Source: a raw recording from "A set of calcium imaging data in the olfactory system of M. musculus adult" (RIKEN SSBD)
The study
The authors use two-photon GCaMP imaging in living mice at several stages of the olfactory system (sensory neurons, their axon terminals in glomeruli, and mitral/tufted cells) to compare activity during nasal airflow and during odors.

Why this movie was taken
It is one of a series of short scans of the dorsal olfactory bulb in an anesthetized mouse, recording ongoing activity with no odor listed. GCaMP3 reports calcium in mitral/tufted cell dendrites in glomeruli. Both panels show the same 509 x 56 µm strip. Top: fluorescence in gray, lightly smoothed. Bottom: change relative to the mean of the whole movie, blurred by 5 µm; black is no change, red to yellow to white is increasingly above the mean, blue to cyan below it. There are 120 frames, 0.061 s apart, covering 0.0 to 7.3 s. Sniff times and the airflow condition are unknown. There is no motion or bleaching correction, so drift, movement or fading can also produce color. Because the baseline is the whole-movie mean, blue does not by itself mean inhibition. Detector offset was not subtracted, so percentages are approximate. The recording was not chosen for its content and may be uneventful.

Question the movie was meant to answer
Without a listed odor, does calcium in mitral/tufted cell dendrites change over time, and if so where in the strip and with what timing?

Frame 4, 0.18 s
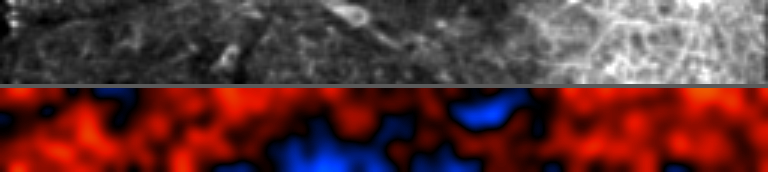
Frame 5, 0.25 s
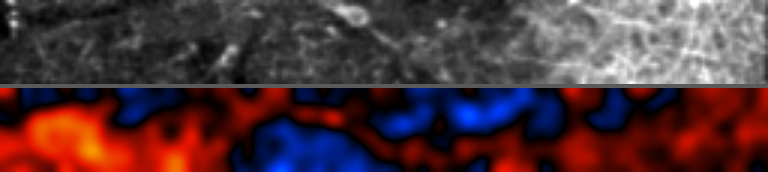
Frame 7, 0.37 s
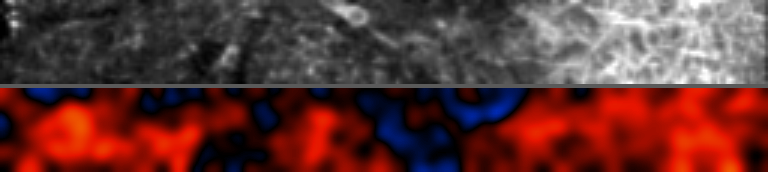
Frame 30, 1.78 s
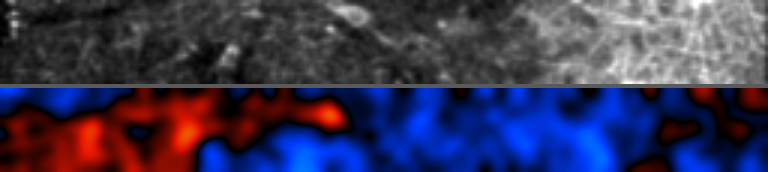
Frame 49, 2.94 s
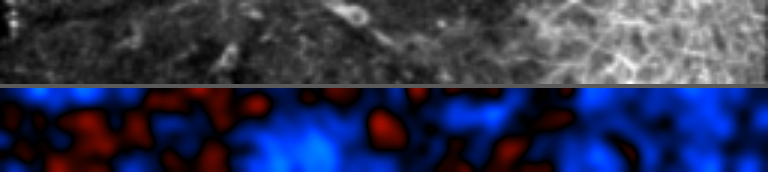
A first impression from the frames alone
The glomerular swings fall faster than the same indicator decays in the bursting cell. Seen: the glomerulus drops from about 10% above its mean to 8% below it in roughly one frame (0.12-0.18 s), and from 16% above to 8% below in about 0.2 s (6.44-6.63 s). In the same scan the bursting process takes about 0.4 s to lose half its rise, and its body about 0.8 s. Known: GCaMP3 decays over hundreds of milliseconds and should attenuate a 2.7 Hz signal. Inference: either small dendrites clear calcium much faster than the larger cell, whose own spiking may also outlast its peak, or the rhythm includes a non-calcium component such as axial movement or blood-volume absorption. The burst serves as an internal kinetic control that weakens the purely calcium reading of the rhythm.

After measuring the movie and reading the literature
Glomerulus rhythm fits ordinary GCaMP3 calcium signals
A patch of smell-neuron dendrites brightens and dims about 2.7 times per second, faster than a nearby cell's long flare fades, but its quick rise and slower fall (15 of 18 cycles) match what the calcium sensor can do, so a non-calcium artefact is not needed to explain it, though none was directly ruled out.

The decisive test, a calcium-insensitive channel, does not exist for this recording, and neither do breathing, spike or depth records. What follows shows that a non-calcium component is unnecessary in one glomerulus, not that it is absent.

That glomerulus, below the ring-like soma, brightens and dims at 2.67 Hz, a plausible breathing rate for an anesthetized mouse (established knowledge). The first reader saw that each dimming is faster than the fading of a bursting cell in the same scan. The contrast is real but was overstated: as glomerular averages the two quoted falls run from +5.6 to -4.2 and from +7.9 to -3.9 points. The slow cell is a poor ruler. Across two events and several definitions its process halves in 0.24-0.83 s and its body in 0.24-0.99 s. One indicator in one cell giving such a spread suggests that these decays mainly follow how long the cell stayed active; that is inference.

The reader's refuting pattern, faster rise than fall, is present: 0.16 s up, 0.21 s down, rise shorter in 15 of 18 cycles. Symmetric rhythms sampled and interpolated the same way never gave such a difference in 2,000 simulations. Over three movies the asymmetry is significant in 4 of 6 rhythmic regions, including 19 of 19 cycles in movie 05.

Published kinetics are faster than the reader assumed: 0.13 s from the off-rate at body temperature, 0.19 s half-decay in slice neurons. With those, the falls need resting fluorescence a median 13-19% below the movie mean. A sniff-driven model gives similar rise, fall and half-fall, and shows that half-fall in a steady rhythm barely depends on the indicator, so comparing it with an isolated burst is not like for like. With a half-time of 0.4 s or more the pure-calcium account would strain.

Movement and blood are weakly supported in this glomerulus: rhythmic lateral shift is about 0.07 um, and modulation is 13% inside but 1.3% in the soma just above. Against my reading, the upper-left rhythmic region is not asymmetric (12 of 18 cycles), and the dark band beside it carries the rhythm symmetrically. Blur could explain the band, but a movement or blood part there remains open. Blurring, averaging and colour decoding cannot explain the main asymmetry, which also appears in the gray panel (16 of 18).

Sniff-locked M/T calcium without odor is already published; the nearest paper opened is PMC7378796. The probable source paper could not be read. I conclude that this is most likely ordinary sniff-rhythm calcium beside a cell with longer-lasting activity. Faster clearance in fine dendrites is possible but untested.

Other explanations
1. Axial or lateral movement as the main cause: about 8%. Lateral x-shift does carry the rhythm (38-49% of its >1 Hz power) but is only 0.035 of a 2 um pixel, about 0.07 um, and intensity changes alone could produce it. Brightness gradients explain 5% (glomerulus) and 3% (tuft) of the modulation pattern; brightness explains 89% and 29%. Axial movement could not be tested.

2. Blood-volume absorption as the main cause: about 3%. It should dim the soma and neighbouring tissue too. Ring soma 1.12 points is barely above its off-frequency 95th percentile (0.95) and below its maximum (1.22); a second bright body (x 228) shows none (0.43 against 0.57). The dark band beside the upper-left region is the exception.

3. Faster calcium clearance in thin dendrites than in the larger cell: possible contributor, compatible with the best explanation, not shown. The glomerulus is faster in every comparison, but the two events of one cell differ, so activity duration matters.

4. Aliased heartbeat: unlikely (judgement); at 16.3 Hz sampling it needs about 13.6 Hz.

5. Display, sampling or interpolation artefact: rejected. Two panels agree, no duplicated frames, and a symmetric rhythm sampled identically gives no asymmetry.

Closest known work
NEAREST: PMC7378796 (opened): two-photon GCaMP6f in anesthetized and awake mice; OSN terminals, tufted and mitral cells lock to sniffing without odor. Same phenomenon; differs in indicator, in having sniff records, and no burst comparison in the passages read. Left as new: only the within-scan comparison with one slower cell, which does not support a new mechanism.

PMC6597857 (opened): inhalation-linked M/T calcium at 0.25 Hz; response duration differs by cell type (median 788 versus 1309 ms), so activity duration, not only the indicator, sets decay. 9.5% of superficial tufted and no mitral cells responded to clean air.

PMC3610170 (opened): GCaMP2 in M/T cells, sniff-locked odor responses in anesthetized mice; odor-evoked, not ongoing.

PMC4630588 (opened) and PMC3465963 (opened): GCaMP3 kinetics; neither concerns the bulb.

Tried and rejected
Tests run: registration in three regions, gradient regression of the modulation map, duplicated frames, two-panel comparison, phase-randomised surrogates, and a symmetric-rhythm null plus off-frequency nulls.

Results against my reading: tuft skew only borderline (p = 0.05), though its rise is shorter in 15 of 18 cycles; upper-left region and movie 30 right glomerulus not significant; dark band beside the upper-left region modulated symmetrically. The upper-left phase lead is about 56 degrees by Fourier phase but 36 degrees by instantaneous phase (R = 0.73), drifting from 44 to 22 across the movie, so phase diversity is weak evidence; the tuft is only 3 degrees from the glomerulus. A non-rhythmic left region in the main movie has the largest skew there (+0.69), so skew is not specific to the rhythm.

Burst decay definitions gave 0.24-0.99 s for process and body together. A check stopped at a plotting error after the main movie's numbers; maps redone in a check. A dendrite-versus-soma search gave no bulb GCaMP3 match.

Tests that cannot be run: calcium-insensitive label, axial position, faster scanning, breathing trace.

